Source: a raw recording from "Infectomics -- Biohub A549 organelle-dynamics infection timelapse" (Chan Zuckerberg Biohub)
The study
A collection of live A549 human lung adenocarcinoma cells carrying fluorescent reporters, imaged over time by label-free and light-sheet microscopy with and without flavivirus, to record organelle dynamics during infection. With this marker there are 16 Zika fields (MOI 5, well B3) and 4 uninfected fields (well A3).

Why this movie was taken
It is one of the Zika fields, not chosen for what it shows; fields of one well may overlap. Left: fluorescence, green = TOMM20 (mitochondria; inferred, as the archive labels the plate G3BP1), magenta = pAL17, a viral infection reporter. From general knowledge, not the record, such sensors are anchored in the endoplasmic reticulum and move into the nucleus once cut by the viral protease. Right: label-free phase of the same field, one plane. 67 frames, 30 min apart, 3 to 36 h after infection (start time taken from the archive); 0.227 µm per pixel. Fluorescence is a projection that may miss part of the cells' depth, with gamma 0.7 and fixed contrast; bright parts can saturate. No bleaching, drift or focus correction.

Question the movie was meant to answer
Do the infection reporter's location and brightness, the mitochondria and the cells' shape or number change over this period, and if so when and in which cells?

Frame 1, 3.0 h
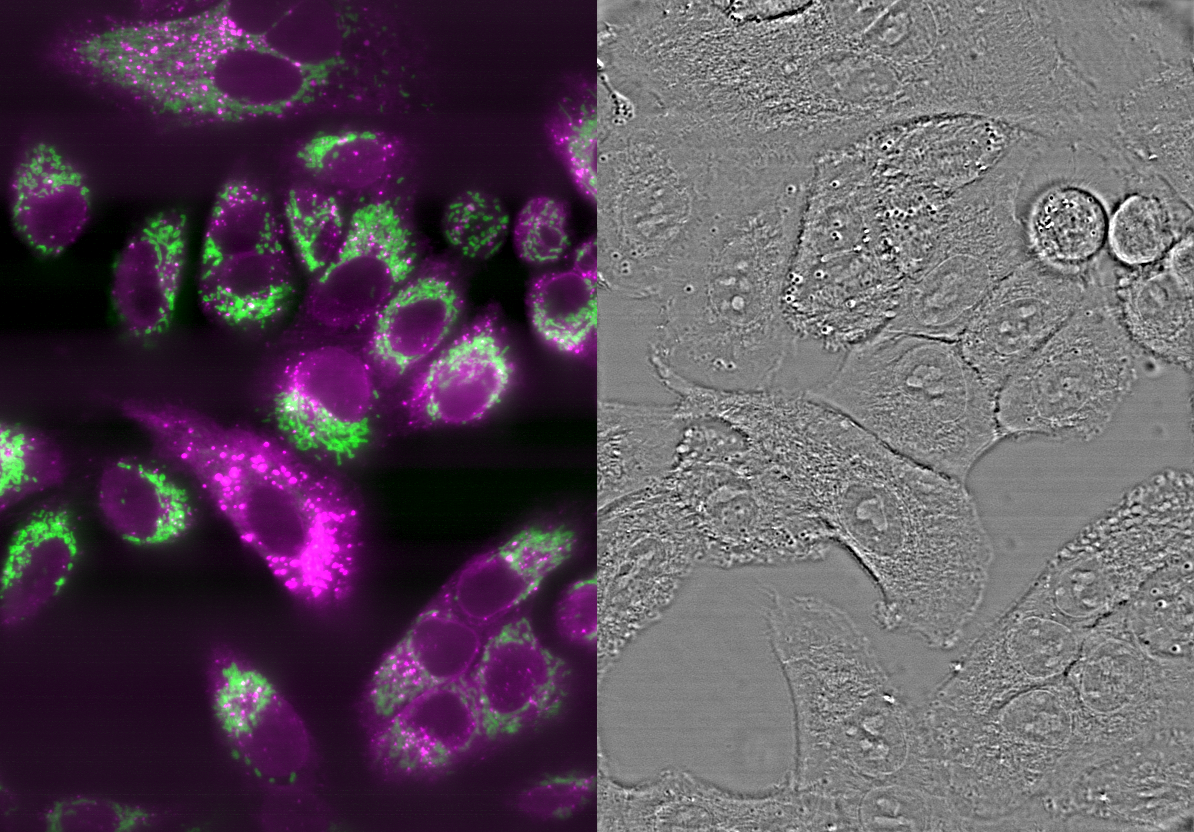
These are A549 cells, lung epithelial cells that spread on the substrate and join into islands, and most look healthy at 3 h. Mitochondria marked by TOMM20 (identity inferred) form short threads and grains packed around the nucleus, often as a cap on one side. Phase shows flat cells with prominent nucleoli, open gaps between islands, and two rounded cells side by side that could be dividing, newly divided or loosely attached.

Zika virus enters by endocytosis, then translates its polyprotein at the endoplasmic reticulum, where the NS2B-NS3 protease cuts it. If pAL17 works like similar sensors, that protease should free it from the membrane and let it gather in the nucleus. At 3 h little protease is expected.

The reporter fits a mostly uncut state: it outlines several nuclear envelopes, which are continuous with the ER, and dots the cytoplasm. A dim nuclear haze is already present in many cells, so only a rise above this baseline would suggest cleavage. Expression varies widely. One elongated cell holds large, very bright puncta around a darker nucleus, with almost no visible TOMM20; these are probably reporter aggregates or lysosomal deposits, so its brightness alone does not indicate infection.

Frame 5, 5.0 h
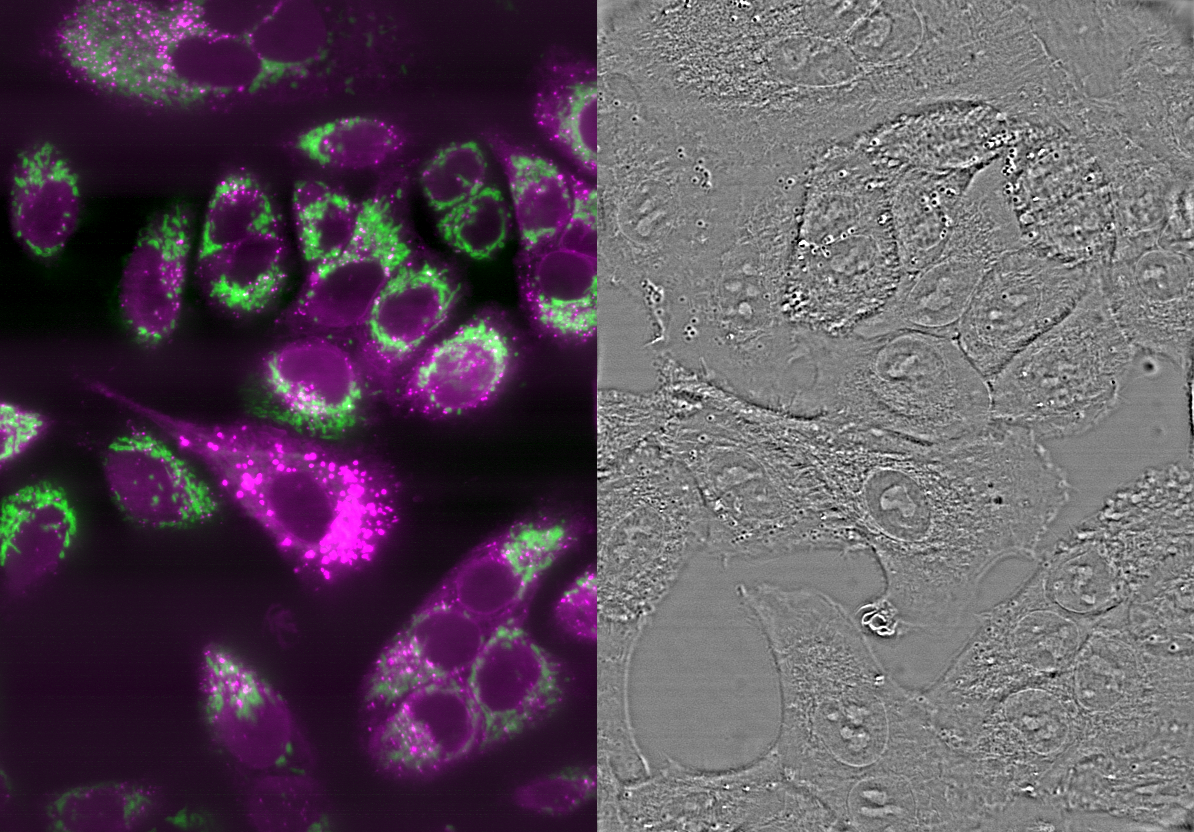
One of the two rounded cells was in mitosis: by 3.5 h it has split into two small, blebbing daughters, and by 5 h these lie flat side by side. Its mitochondria were scattered as grains while it was round and now ring each daughter's nucleus, so both inherited a share as they rebuilt their interphase layout. The other rounded cell flattens by 4 h without visibly dividing; it may have just finished mitosis. Cells are therefore still dividing in the infected well, though each cell's infection status is unknown.

The puncta-rich cell is migrating. It opens a broad, flat lamella into the gap on one side, its bright deposits spread toward that front, and its rear thins into a long tail, probably as actin pushes the front and old adhesions hold the back.

The reporter shows no sustained nuclear rise in any cell, and the puncta-rich cell's nucleus stays darker than its cytoplasm. Protease activity is thus undetectable so far, as expected this early.

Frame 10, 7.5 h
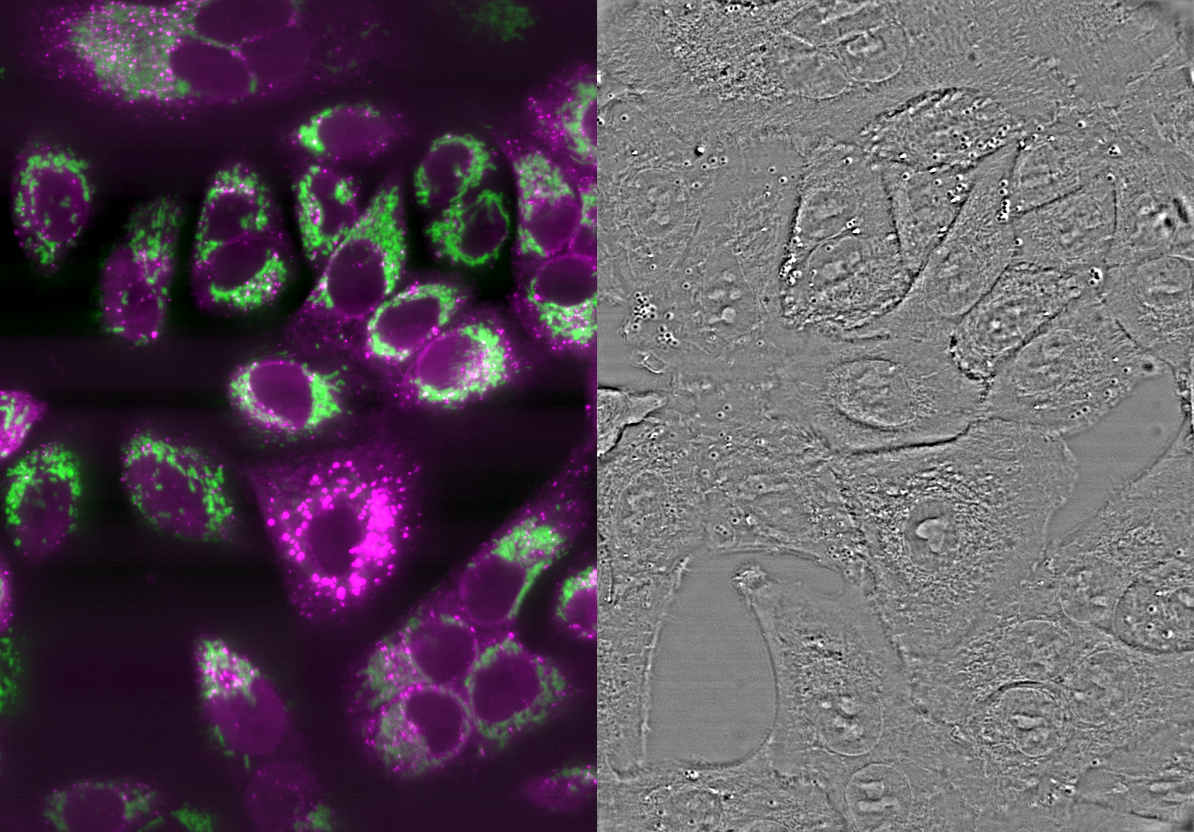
The puncta-rich cell stops being a stretched migrator and spreads out. Its long tail thins and is gone by about 6.5 h, leaving a small bright fragment beside its old path, possibly membrane torn off as the last adhesions released. The cell body becomes broad and polygonal. Its deposits, earlier packed toward the front, loosen and ring the still-dark nucleus by 7 h, so they are mobile, as lysosome-like vesicles carried on microtubules would be, though passive rearrangement with cell shape could also do this.

In phase, this cell's lamella closes most of the gap beneath it and meets the neighbouring island, and contact may be what ends its polarised migration. The teardrop gap stays open. The neighbour just above shifts its mitochondria from a cap below its nucleus to both sides of it, while other cells keep thread-like perinuclear mitochondria.

No followed nucleus gains a clear reporter signal, so infection remains undetected rather than excluded.

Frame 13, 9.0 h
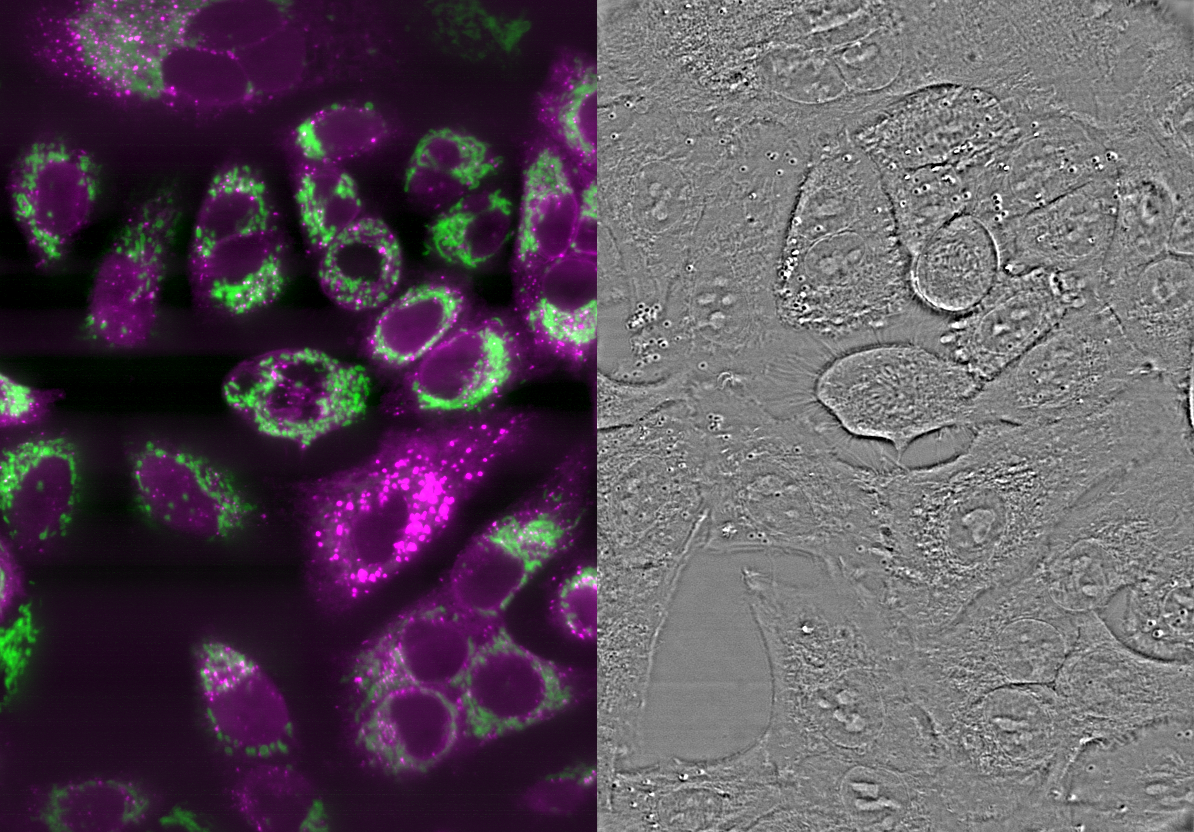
Two neighbouring cells in the central island enter mitosis, the upper one first. By 8.5 h it is pulling in its edges, and its sharply bounded nucleus gives way to a region containing mitochondria and reporter puncta. By 9 h it is round, with granular mitochondria ringing a dark centre, probably where chromosomes and spindle exclude organelles. The lower cell starts the same change by 9 h: it contracts, leaving fine retraction fibres and a small gap beneath it, while puncta and mitochondria appear across its former nucleus. Nuclear envelope breakdown probably explains this mixing, and the loss of their nuclear haze should not be read as a change in protease activity.

The puncta-rich cell polarises again, so contact had only paused its migration. It pushes a front toward the upper-right gap, which is covered by 8.5 h, and deposits stream into that front by 9 h. Its nucleus stays dark, and no interphase nucleus shows a clear reporter gain.

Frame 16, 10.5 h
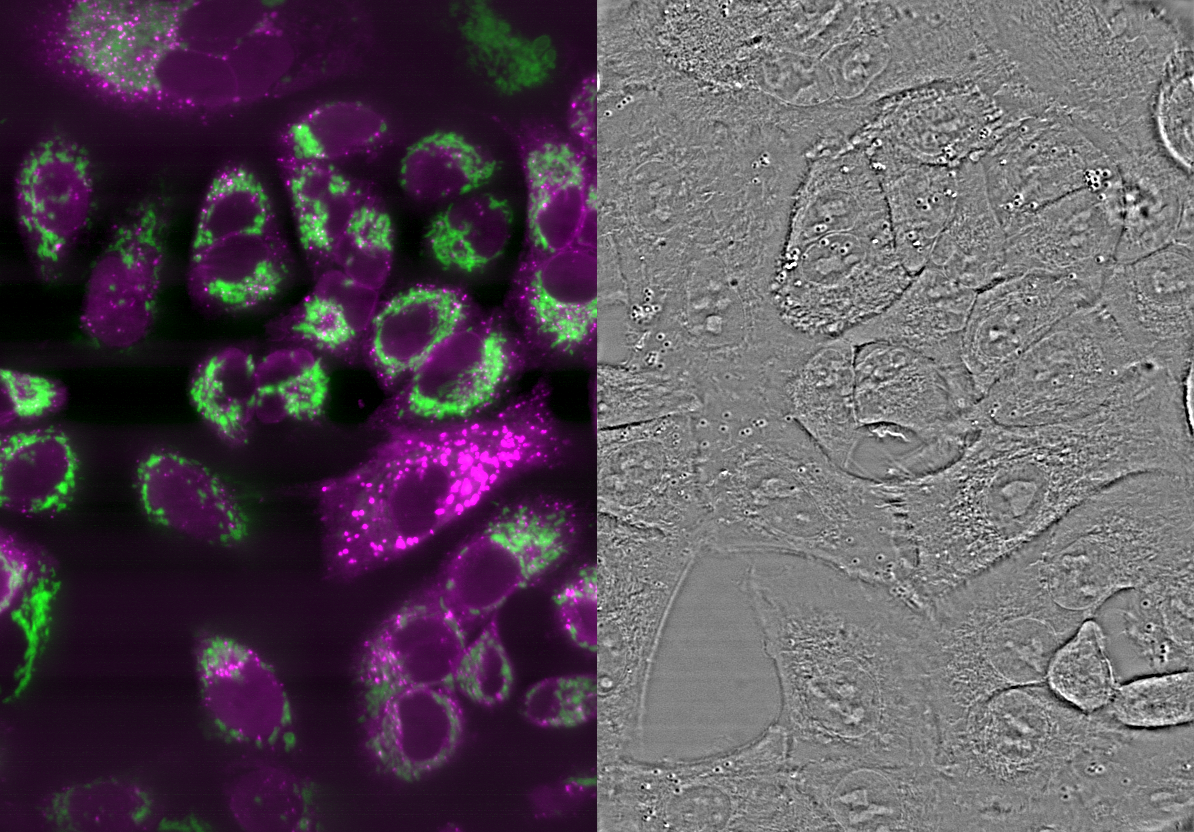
Three cells complete mitosis in this interval, so division continues with no visible block, though their infection status is unknown. The upper rounded cell has two daughters by 9.5 h. The lower is round at 9.5 h and divided by 10 h. A neighbour in the lower-right cluster goes from flat at 9 h to two small, blebbing daughters at 10 h.

In both central pairs the new nuclei come to face the former division plane, with mitochondria, now more thread-like, capping the outer sides. The centrosomes left at the old spindle poles probably organise the microtubules that gather them there.

Smooth reporter haze returns to these daughter nuclei as they reform, by 10 h in the upper pair and 10.5 h in the lower. Resealed envelopes are probably re-importing or retaining soluble reporter, so this restores the baseline rather than showing new cleavage.

The puncta-rich cell keeps extending toward the upper right, deposits following its front, with its nucleus still dark. No interphase nucleus gains clear signal.

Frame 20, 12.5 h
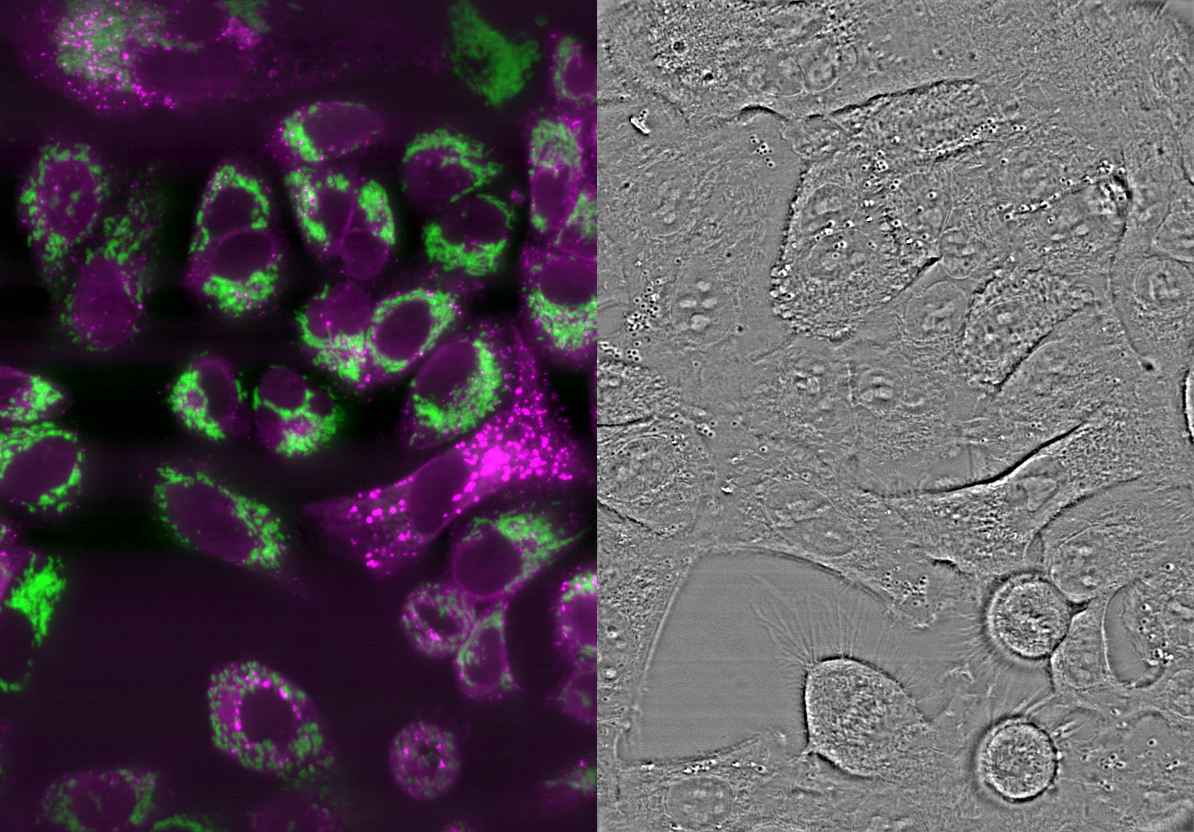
Three more cells enter mitosis one after another, so division continues without a visible block. In the lower-right cluster, one cell contracts by 11 h, is round by 11.5 h and has not divided by 12.5 h. Its upper neighbour keeps a clear nuclear outline while retracting at 12 h, then is round at 12.5 h, with organelles around a dark central bar that is probably the chromosome plate. The large cell beside the teardrop gap pulls in from 12 h, leaving retraction fibres that keep it tethered and probably guide re-spreading. The enlarged gap thus reflects rounding, not cell loss. Its nuclear haze breaks up as organelles mix in, as expected of envelope breakdown.

Both lower central daughters have rebuilt divided nuclei: the reporter-lined envelope encloses two or more rounded lobes in each by 11.5 h, so chromosomes probably scattered at anaphase and envelopes closed around separate groups. Zika can drive multipolar spindles in some other human lines (PMC5303270), but lobed nuclei also occur in uninfected A549 fields, so virus is not needed to explain this. Their mitochondria now encircle small reporter-dotted zones beside the nuclei, possibly centrosome and Golgi regions.

The puncta-rich cell narrows as deposits crowd ahead of its nucleus, which stays darker than the cytoplasm. No interphase nucleus shows a clear, sustained reporter gain.

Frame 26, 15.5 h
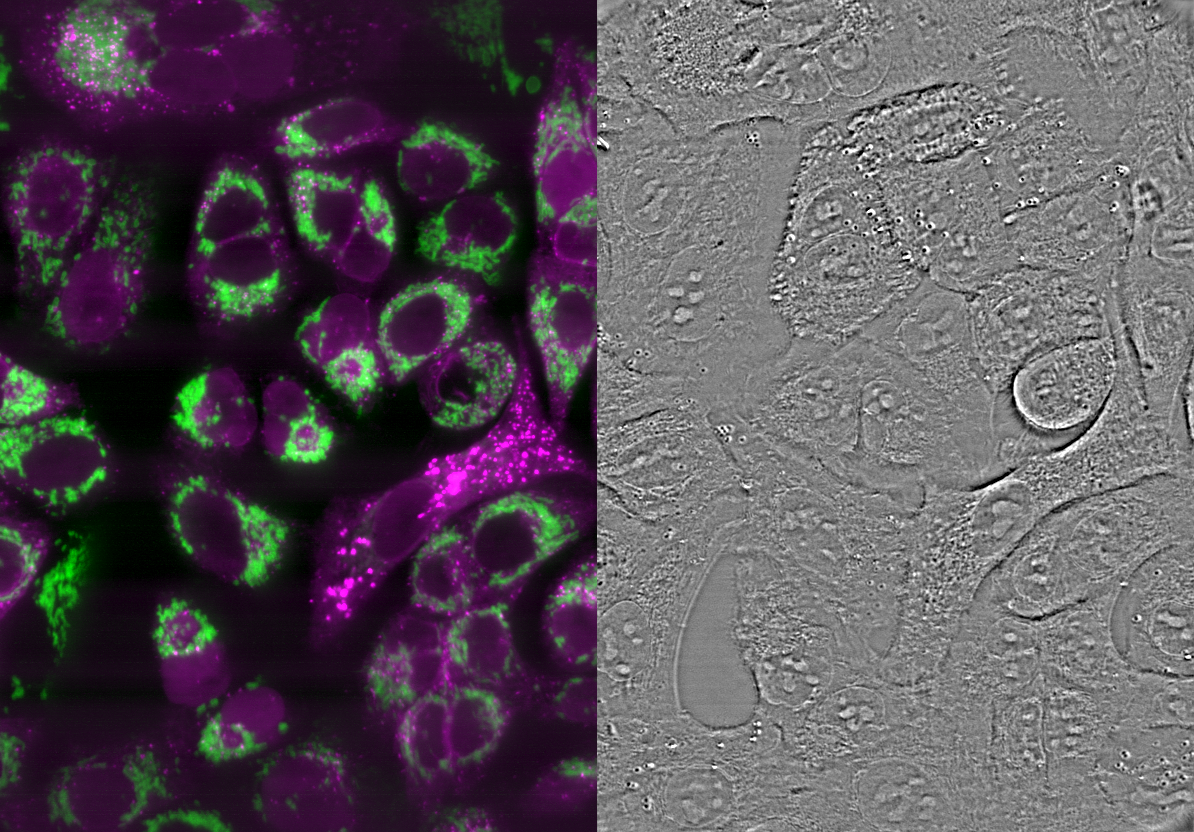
A cell near the upper right gives the first interphase rise of nuclear reporter. Its nucleus is dark inside a reporter-lined envelope until 12.5 h, then fills smoothly from about 13 h and gains roughly half again by 15.5 h, when it matches the cytoplasm. It never rounds, so post-mitotic recovery cannot explain this; protease cleavage is plausible if the rise persists. The puncta-rich nucleus stays well below its cytoplasm.

All three mitotic cells finish dividing, so their rounding was normal mitosis rather than virus-driven detachment. The large cell beside the teardrop gap and the lower round cell have each split by 13 h, and the other round cell, still blebbing at 13 h, is two cells by 13.5 h. The large cell's daughters spread and the gap shrinks steadily. Smooth haze returns to both nuclei by 13.5 h at about the mother's level, so this is recovery rather than new cleavage. By 14 h mitochondria ring a reporter-dotted zone on the side away from the sister, as in the central pairs, which fits a centrosome and Golgi region re-forming after division.

The cell above the puncta-rich cell contracts by 15 h and is round by 15.5 h, its mitochondria scattered around a dark, probably chromosome-filled centre. The puncta-rich cell's deposits now also collect in a lower protrusion, suggesting its single-front polarity is weakening.

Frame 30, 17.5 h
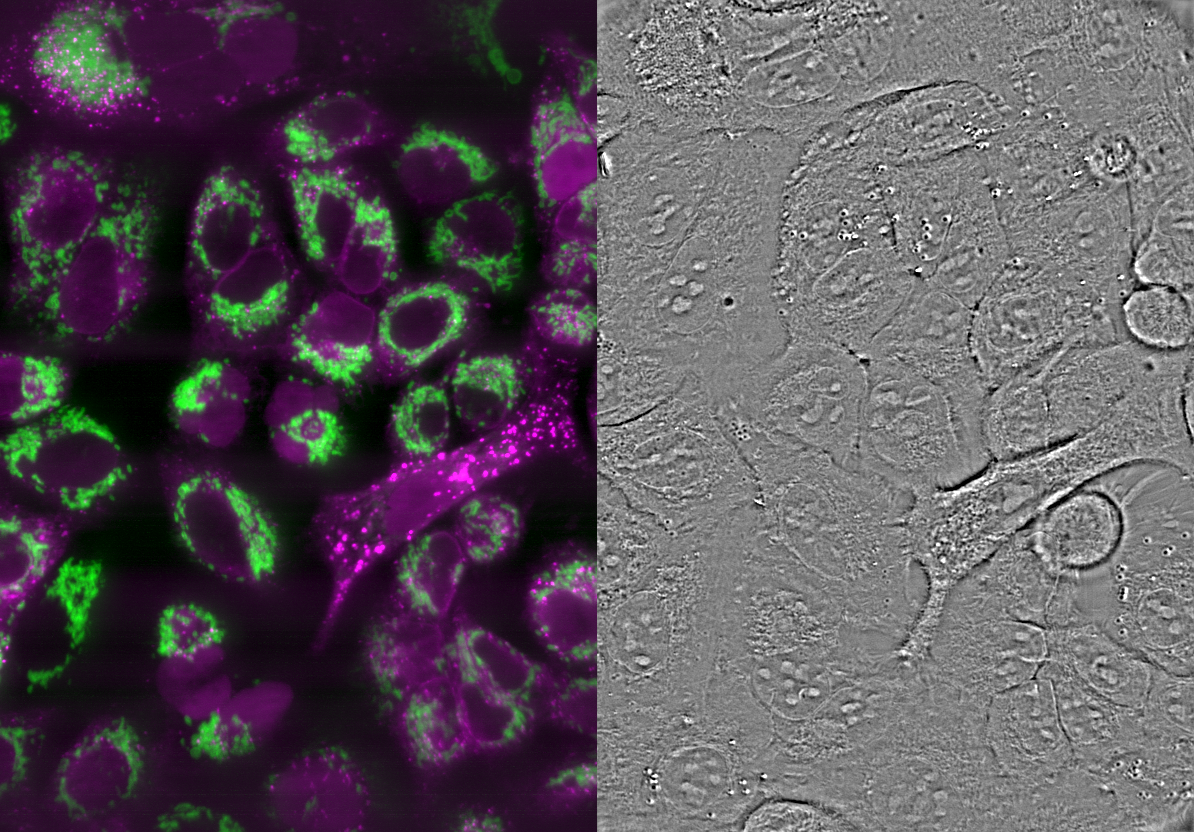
Reporter now enters a second interphase nucleus, that of the puncta-rich cell, while the upper-right nucleus keeps filling. The puncta-rich nucleus more than doubles in brightness between 15.5 and 17.5 h, from about half to nearly nine tenths of the cytoplasm between deposits. Protease cleavage could do this, but the cytoplasm brightens too as the cell narrows and thins its lower protrusion into a tail, so a thicker cell may raise part of the projected signal. The upper-right nucleus is a stronger case: it climbs by about a third over a steady cytoplasm and now clearly exceeds it. The lobed central daughter nuclei also fill smoothly, though their cytoplasm has not yet cleared.

Division continues nearby. The round cell above the puncta-rich cell splits by 16 h, and its daughters have mitochondria around their nuclei by 16.5 h and flatten by 17.5 h. Its lower-right neighbour mixes organelles into its nuclear region at 16 h, rounds by 16.5 h and remains undivided. A cell near the right edge rounds at 16.5 h and has probably divided by 17.5 h.

The teardrop gap closes as bordering cells spread. Mitochondria elsewhere keep their perinuclear networks.

